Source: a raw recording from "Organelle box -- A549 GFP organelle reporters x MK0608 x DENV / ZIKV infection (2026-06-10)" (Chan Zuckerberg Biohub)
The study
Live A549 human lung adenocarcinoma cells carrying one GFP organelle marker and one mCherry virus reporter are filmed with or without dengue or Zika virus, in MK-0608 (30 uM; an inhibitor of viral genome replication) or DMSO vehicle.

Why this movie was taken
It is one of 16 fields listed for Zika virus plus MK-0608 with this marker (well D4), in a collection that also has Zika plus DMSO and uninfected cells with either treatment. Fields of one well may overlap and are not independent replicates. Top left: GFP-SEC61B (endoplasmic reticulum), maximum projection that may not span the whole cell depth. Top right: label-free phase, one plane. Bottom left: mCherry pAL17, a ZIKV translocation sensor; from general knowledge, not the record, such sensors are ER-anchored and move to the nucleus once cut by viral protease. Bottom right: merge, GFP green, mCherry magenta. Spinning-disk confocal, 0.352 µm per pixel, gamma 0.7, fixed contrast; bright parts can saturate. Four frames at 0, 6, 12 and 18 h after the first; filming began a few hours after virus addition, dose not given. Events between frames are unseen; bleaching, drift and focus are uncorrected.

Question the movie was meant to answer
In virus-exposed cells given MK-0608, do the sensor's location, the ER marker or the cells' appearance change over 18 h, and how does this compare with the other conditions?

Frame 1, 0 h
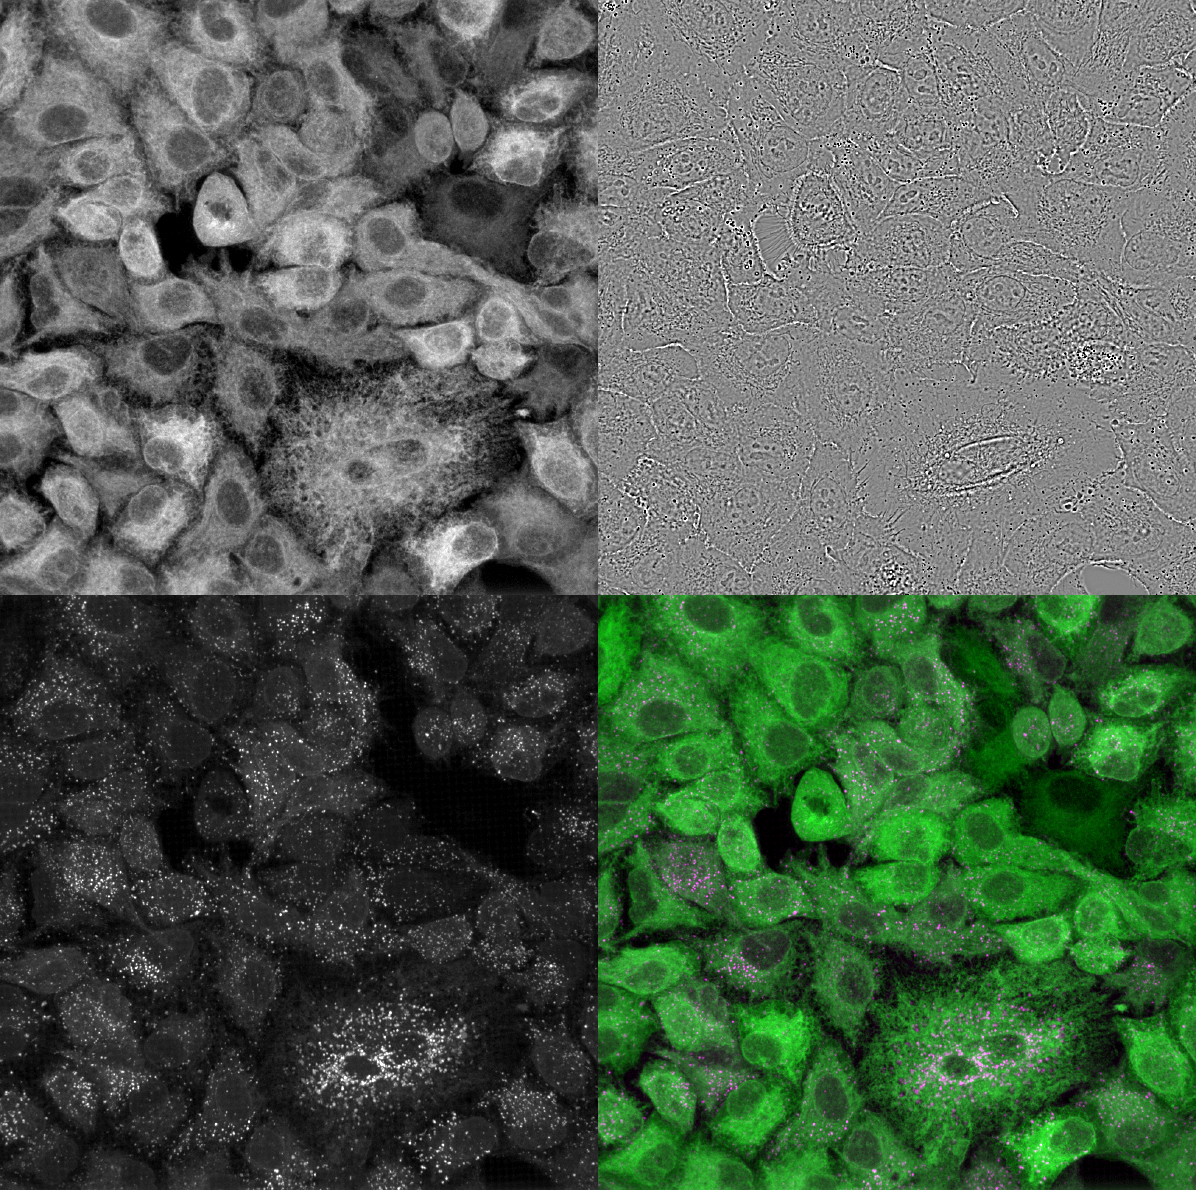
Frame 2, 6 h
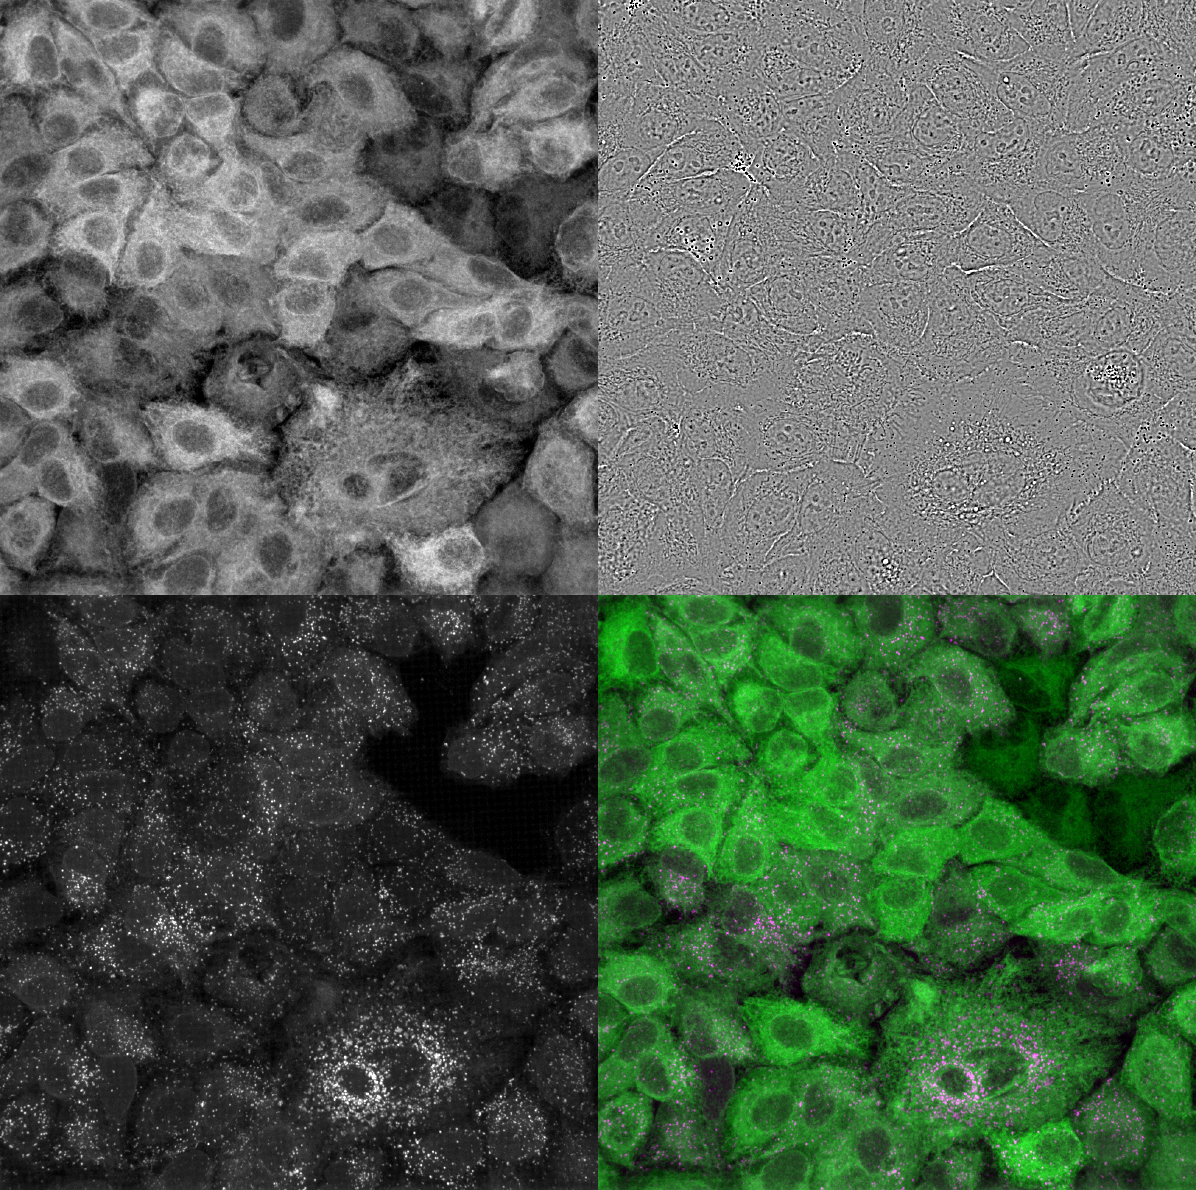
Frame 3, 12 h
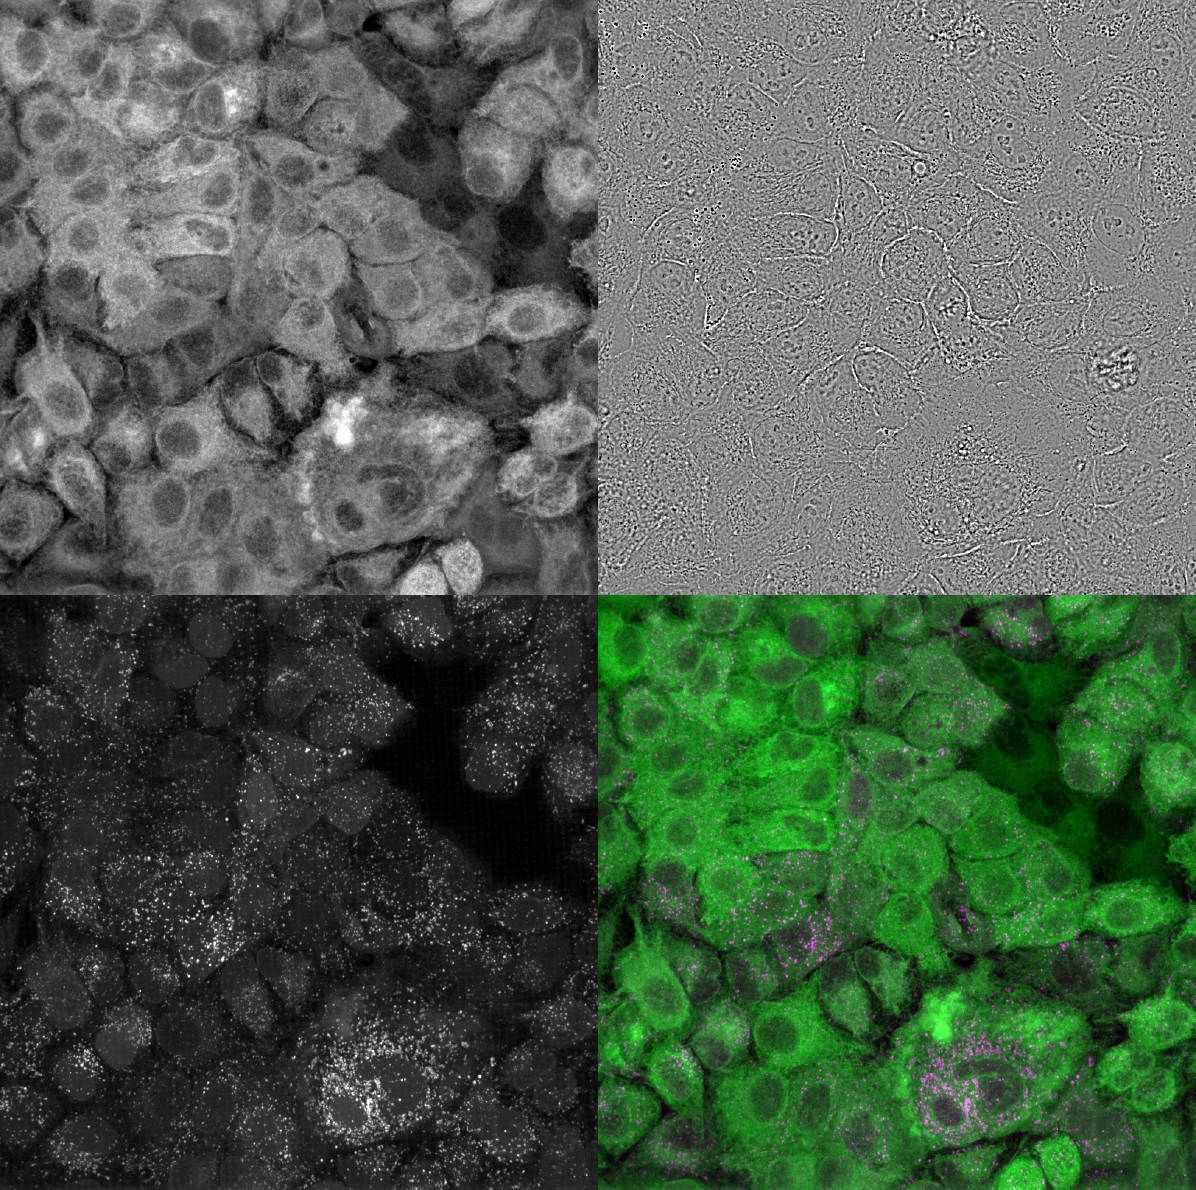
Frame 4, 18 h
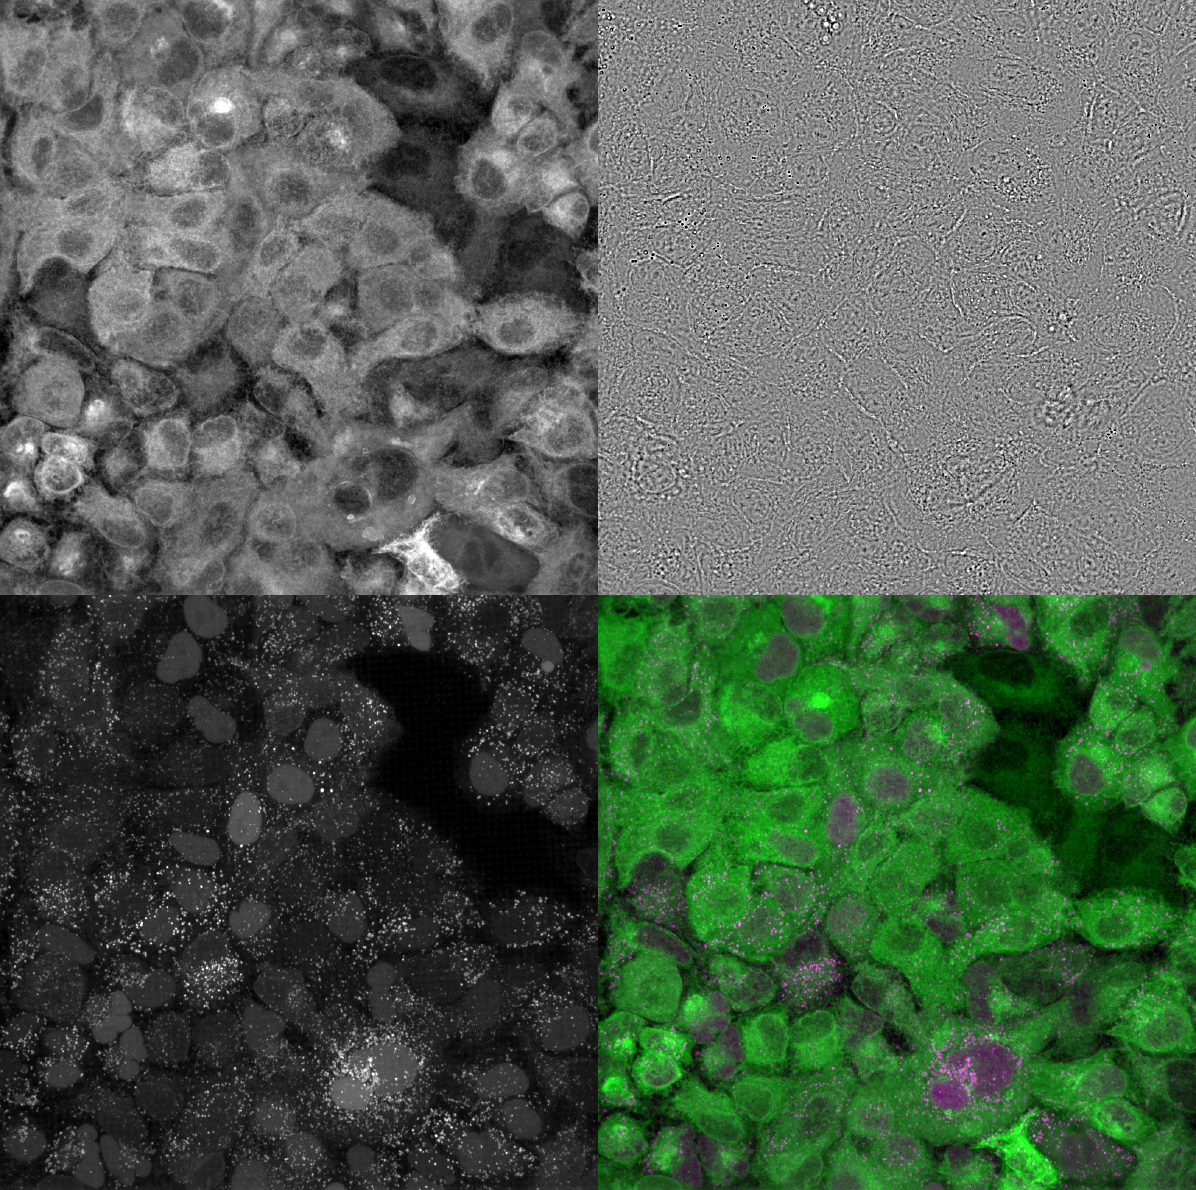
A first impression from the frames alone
Sensor release without obvious ER remodelling in many cells. Several nuclei in the upper sheet are filled with mCherry while SEC61B in the same cells stays evenly spread and the nuclei stay oval. Only one upper cell and some lower-left cells pair filling with a dense ER mass. In the notes, the two features commonly go together in Zika plus DMSO. MK-0608 may uncouple them: enough protease to cut the sensor, but too little replication to gather ER into a visible mass. The simpler alternative is that these cells are at an earlier stage of the same course.

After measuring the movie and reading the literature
Zika sensor trips without ER clumping under drug
In one well of Zika-exposed cells given a replication-blocking drug, the infection sensor had moved into many nuclei by 18 hours while the endoplasmic reticulum often still looked ordinary, whereas undrugged cells with equally bright nuclei had more often begun to gather it beside the nucleus.

First, what could not be tested: viral protease, double-stranded RNA, times beyond 18 h, and a second well per condition. Cause is therefore open.

When Zika makes its protease, the ER-tethered sensor is cut and mCherry collects in the nucleus (established for such sensors). In vehicle this goes with a striking change: SEC61B gathers beside the nucleus from 6 h and becomes a bright compact body by 12-18 h, often beside an indented nucleus. The uninfected fields opened do not show this pair of changes.

With virus and MK-0608, filling is faint at 12 h and clear at 18 h. The reader's observation holds: of 30 filled cells scored in the main movie, 18 had even ER, 11 a diffuse gathering and one a compact mass. A second field of the well gave 11, 10 and 9, so the near absence of masses is special to the main field.

The reader's own refutation test asks whether equally faint vehicle nuclei have equally ordinary ER. By eye they do not: even ER in 22 of 44 drug cells at 18 h against 2 of 33 vehicle cells at 6 h, compact masses in 8 of 44 against 18 of 33, with condition hidden. Background subtraction and a second scoring kept the direction. But an automatic ER ratio, noisy as it is, shows no difference from vehicle at 6 h (2.05 against 2.00), only from vehicle at 12 h. Also, 8 of 61 filled vehicle cells at 12 h had even ER. The result rests on one scorer who had seen the fields.

Display could contribute. GFP is a maximum projection of unknown depth, and the drug sheets are denser, with more haze in the main movie; this could flatten a faint gathering. It cannot hide all of them, since 10 of 60 drug cells show compact masses. Gamma was undone and saturation is rare. Four frames miss events between them.

My reading, an inference, is a lag: the sensor integrates small amounts of protease while ER gathering needs more viral protein or replication. Some drug cells gather ER between 12 and 18 h, so this is not a block. Uniform delay, density and well differences stay live.

The record has no paper. The nearest work, a dengue dual reporter, found nuclear sensor and perinuclear ER signal rising together (PMC9640912). I did not find the two separated by a polymerase inhibitor in print. The finding is modest and mechanistically expected, useful as a caution that equal sensor signal may not mean equal infection.

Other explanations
1. Same course at an earlier stage, uniform delay (the reader's alternative), about 18%. For: drug cells fill later and some then form masses; 8/61 filled vehicle cells at 12 h also had even ER; the automatic ratio finds drug 18 h equal to vehicle 6 h. Against: by eye, only 2/33 equally faint vehicle cells at 6 h had even ER.
2. Optical or density effect, about 18%. For: drug sheets are denser at 18 h than vehicle at 6 h, main background is higher (0.034 against 0.022-0.024), and a maximum projection in crowded cells can lower the contrast of a gathering. Against: 10/60 drug cells do show compact masses, and background subtraction kept the effect.
3. Sensor expression, virus dose or well difference between D4 and C4, about 12%: not testable with one well each.
4. Nuclear filling unrelated to infection, about 2%: uninfected drug-treated cells do not show it.

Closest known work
Nearest: PMC9640912 (opened at passages): FlavER, an ER-anchored protease-released nuclear reporter with an ER marker, filmed in U2OS with dengue. Nuclear reporter correlates strongly with perinuclear ER intensity (the Figure 8B caption says so). Same: live sensor against ER. Left as new: Zika, ER distribution rather than intensity, and a polymerase inhibitor under which the two partly separate; none was in the passages read.
PMC5850402 (opened at passages): Zika NLS-GFP sensor in live cells including A549; translocation from 9.5 h, none in mock. No ER remodelling or polymerase drug in the passages read.
PMC4862633 (opened at passages): 7-deaza-2'-C-methyladenosine, the same compound as MK-0608 (established knowledge), inhibits Zika replication; EC50 said to be comparable to 5-15 uM in related flaviviruses. No live ER readout in the passages read.
PMC11915877 (opened at passages): Japanese encephalitis virus NS1 alone concentrates ER; under lipid drugs that lower infection, ER still concentrates while main replication organelles are hindered. A related dissociation with another virus and drug.
PMC6508626 (title, abstract opening and one passage): dengue NS1-NS4A-2K-4B interaction needed for RNA replication but not for organelle formation, which suggests that protein supply matters.
PMC7708840 (abstract only): Zika induces dense central ER matrices.

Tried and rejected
A check returned no output. Automatic nuclear segmentation outlined whole cells and puncta and found 'nuclei' in uninfected fields, so hand-picked seeds were used; picking was not blind to condition. First mock seeds fell largely in gaps and were replaced for scoring. The automatic ER ratio is sensitive to neighbouring cells; its null result at 6 h is reported, not discarded. Blinding was imperfect: I had seen all fields, and one scorer did both passes. Two of 182 crops and one of 109 were not displayed. Cells in a field are not independent, so p-values describe these fields only. Cells in a check were followed by fixed position, not formally tracked. Staining for NS3 or double-stranded RNA, later frames and other wells: not possible here.

